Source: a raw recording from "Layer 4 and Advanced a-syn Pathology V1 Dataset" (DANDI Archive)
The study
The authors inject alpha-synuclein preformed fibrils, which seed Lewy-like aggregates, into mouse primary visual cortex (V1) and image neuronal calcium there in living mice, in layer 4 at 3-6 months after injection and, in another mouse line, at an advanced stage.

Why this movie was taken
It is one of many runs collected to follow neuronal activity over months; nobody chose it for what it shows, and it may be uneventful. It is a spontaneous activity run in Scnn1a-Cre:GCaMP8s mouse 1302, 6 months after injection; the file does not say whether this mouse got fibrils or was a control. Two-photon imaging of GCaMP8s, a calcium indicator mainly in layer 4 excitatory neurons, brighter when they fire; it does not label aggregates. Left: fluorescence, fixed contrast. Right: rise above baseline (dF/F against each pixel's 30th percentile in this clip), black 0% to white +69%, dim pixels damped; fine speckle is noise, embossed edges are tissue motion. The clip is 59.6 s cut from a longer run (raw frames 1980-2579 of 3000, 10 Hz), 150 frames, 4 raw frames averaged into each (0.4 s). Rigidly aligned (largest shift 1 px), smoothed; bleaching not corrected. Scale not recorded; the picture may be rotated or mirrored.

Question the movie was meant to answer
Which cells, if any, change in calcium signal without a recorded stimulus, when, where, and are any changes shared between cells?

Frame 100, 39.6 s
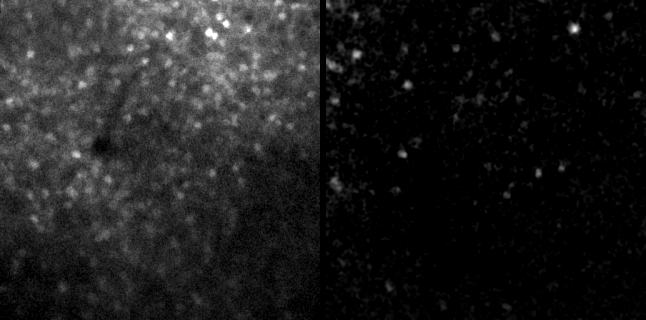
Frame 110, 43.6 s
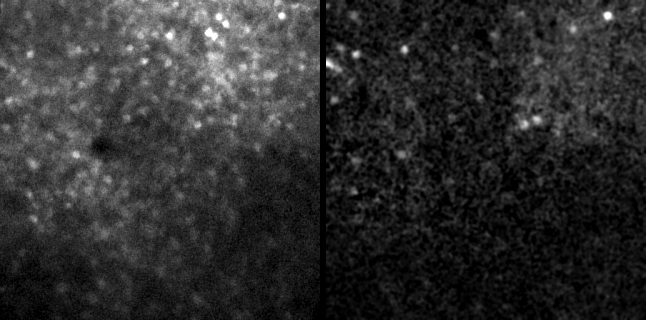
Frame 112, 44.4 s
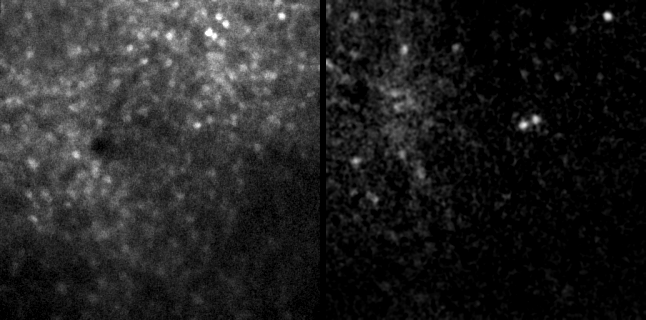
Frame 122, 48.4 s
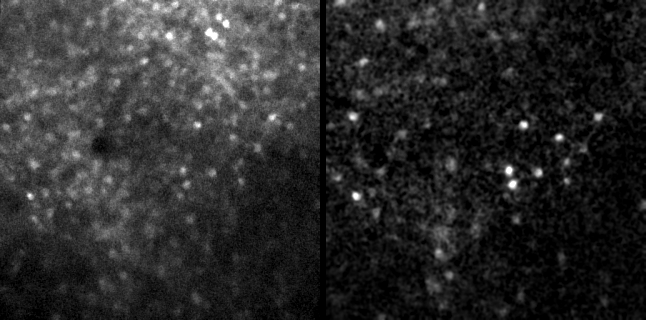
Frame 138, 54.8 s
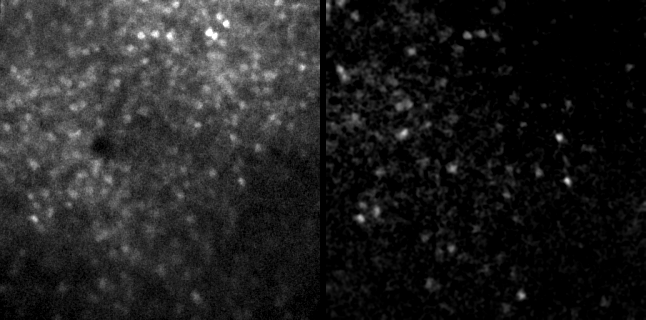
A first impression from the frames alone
Regional diffuse patch appears in different sectors in turn, and local cells light up in it. Seen: at 43.6 s haze fills the bright-cluster side, where a close pair switches on. At 44.4 s it surrounds the vessel while the cluster side is dark, and by 45.6 s a compact set of somata there is raised. By 47.6-49.2 s a weaker patch lies in the middle and far part of the field, with several somata inside it. The notes treat the vessel patch alone and regard the first as possible brightness change. Inference: the three could be one slowly shifting zone of synaptic drive (seconds, far slower than known fast cortical waves), or separate local up-events. Uneven axial motion or blood-volume change moving across a tilted plane could mimic this. It happened once in this clip.

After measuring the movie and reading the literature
Three separate activity patches in visual cortex
In the resting visual cortex of one mouse, three regions of diffuse calcium glow brightened one after another within about six seconds, and they look like separate local bursts rather than one patch moving across the tissue, although the timing of the first two is close enough that a link between them is not excluded.

The first reader saw haze appear in three parts of the field in turn and asked whether one zone of synaptic drive was moving. All three patches are there. Movement is not supported, but some tests could not be run: no raw 10 Hz frames, no full 3000-frame run, no z-stack.

I masked somata and removed the field-wide signal. At 43.6 s the upper-right tissue brightened for one 0.4 s frame, by 14% where the field as a whole rose 7%. Two cells at its border switched on. At 44.4 s a second patch rose above the vessel, peaked at 44.8 s (18% over the region, 27% at its centre) and faded over about 2 s, with the field median flat. From 47.6 to 49.6 s a third, weaker patch appeared low in the field; most of its rise was shared by the whole field. Cells were recruited inside the second patch (7 of 44 against 20 of 342 outside) and the third (5 of 12 against 35 of 374). For the first, 3 of 49 is no more than the same cells reach in 13% of other windows.

Four-frame averaging, rigid alignment and a fixed baseline do not create a local patch, but subtracting the field median can darken other sectors, and averaging could hide transit faster than 0.4 s. Residual shifts were small and fine texture stayed matched. Silent structures brightened with the mean, as they do throughout the clip, so the first reader's own test is undecided and axial motion remains possible, mainly for the one-frame first patch.

A slowly moving zone should cross the tissue between. The strip between the first two patches stayed near or below the field median, and the second patch rose and faded in place. None of three earlier frames resembling the first patch was followed by the second. The lead/lag test found no excess in six movies, but its positive control missed discrete sequences.

Patches occur in 5 of 5 other movies, 21-35 per minute, and a third of 16-frame windows in this clip contain three or more. Against a purely accidental succession, the two largest patches of the clip peak three frames apart (p=0.046, post hoc), and such close large pairs are scarce in the other movies (2 seen, about 10 expected). A link between those two stays open.

Cause is untested. The mouse's treatment is not stored and no paper was found. Spatially structured neuropil activity in V1 is known in layer 2/3 (PMC5519560); what is left here is one layer 4 episode.

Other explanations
One slowly shifting zone of synaptic drive: about 7%. Against: no transit, gaps, different durations. For: a faint diagonal warm band below B at f116.
Linked domains active in a loose order: about 9%. For: A and B, the two largest patches, 3 frames apart (p=0.046, post hoc). Against: 0 of 3 earlier A-like frames followed by B.
Axial motion or tilt: about 7%. Against: in-plane shifts at most 0.3 px at f106-126, texture match 0.941-0.953 against median 0.947, cells switching on locally in B and C. For: structure brightened with the mean (A +8% against +14%; B and C about as much as the mean), as it did all through the clip (slope 0.8-1.3), so this is not excluded. A is the most exposed to this rival: one frame, within a field-wide rise, few cells.
Blood-volume or illumination change: about 5%. Against: local boundaries, 0.4 s on and off for A, dark vessel interior (about 57-65 units against a ring of 103-121). The field-wide part at f110 and f123-125 could have such a cause.
Alpha-synuclein effect: cannot be tested; treatment is not stored.

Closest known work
Nearest, opened (passages): PMC5519560, neuropil in mouse V1 layer 2/3. Same: neuropil patches fluctuate independently of the stimulus, strongly correlated over the field, falling with distance; cites Kerr 2005 on spontaneous modulation in large neuropil patches. Differs: layer 2/3, gratings, 200-250 um windows, slow fall-off. What is left as new: a layer 4 example of isolated patches in turn, once.
PMC8643497 (opened passages): striatal alpha-synuclein fibrils, somatosensory layer 2/3; more activity, higher correlation during whisking. Differs: area, layer, neuropil subtracted.
PMC8632658 (opened passages): two-photon calcium or voltage with LFP in barrel cortex; says spontaneous activity makes propagating waves. Differs: no mapping of patches in the passages read.
PMC5955878, PMC9950142, PMC8523565, PMC11136495 (openings only): neuropil in V1 seizures, neuropil as LFP proxy, modelled travelling waves, mesoscale motifs; not opened.

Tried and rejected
Lead/lag asymmetry with independent circular shifts gave an apparent excess here (0.366 vs 0.339); that null broke spatial correlation. With matched surrogates p=0.09 with the episode, 0.63 in frames 1-104, 0.25-0.67 in five other movies. Positive control: it found moving patches of amplitude 0.15 in 3 of 4 settings (p 0.005-0.03; 0.085 with six events), none of four at 0.08, and discrete A-B-C sequences in 0 of 8 settings. The silent-structure test was not diagnostic. The first C onset count (10/30) used regions beyond C; replaced by 5/12. B-to-C lag of 9 frames (r 0.40) fell to 0.14 without the episode. My first claim that such a succession is simply expected by chance was narrowed after a check: true for small patches, not for the two largest.

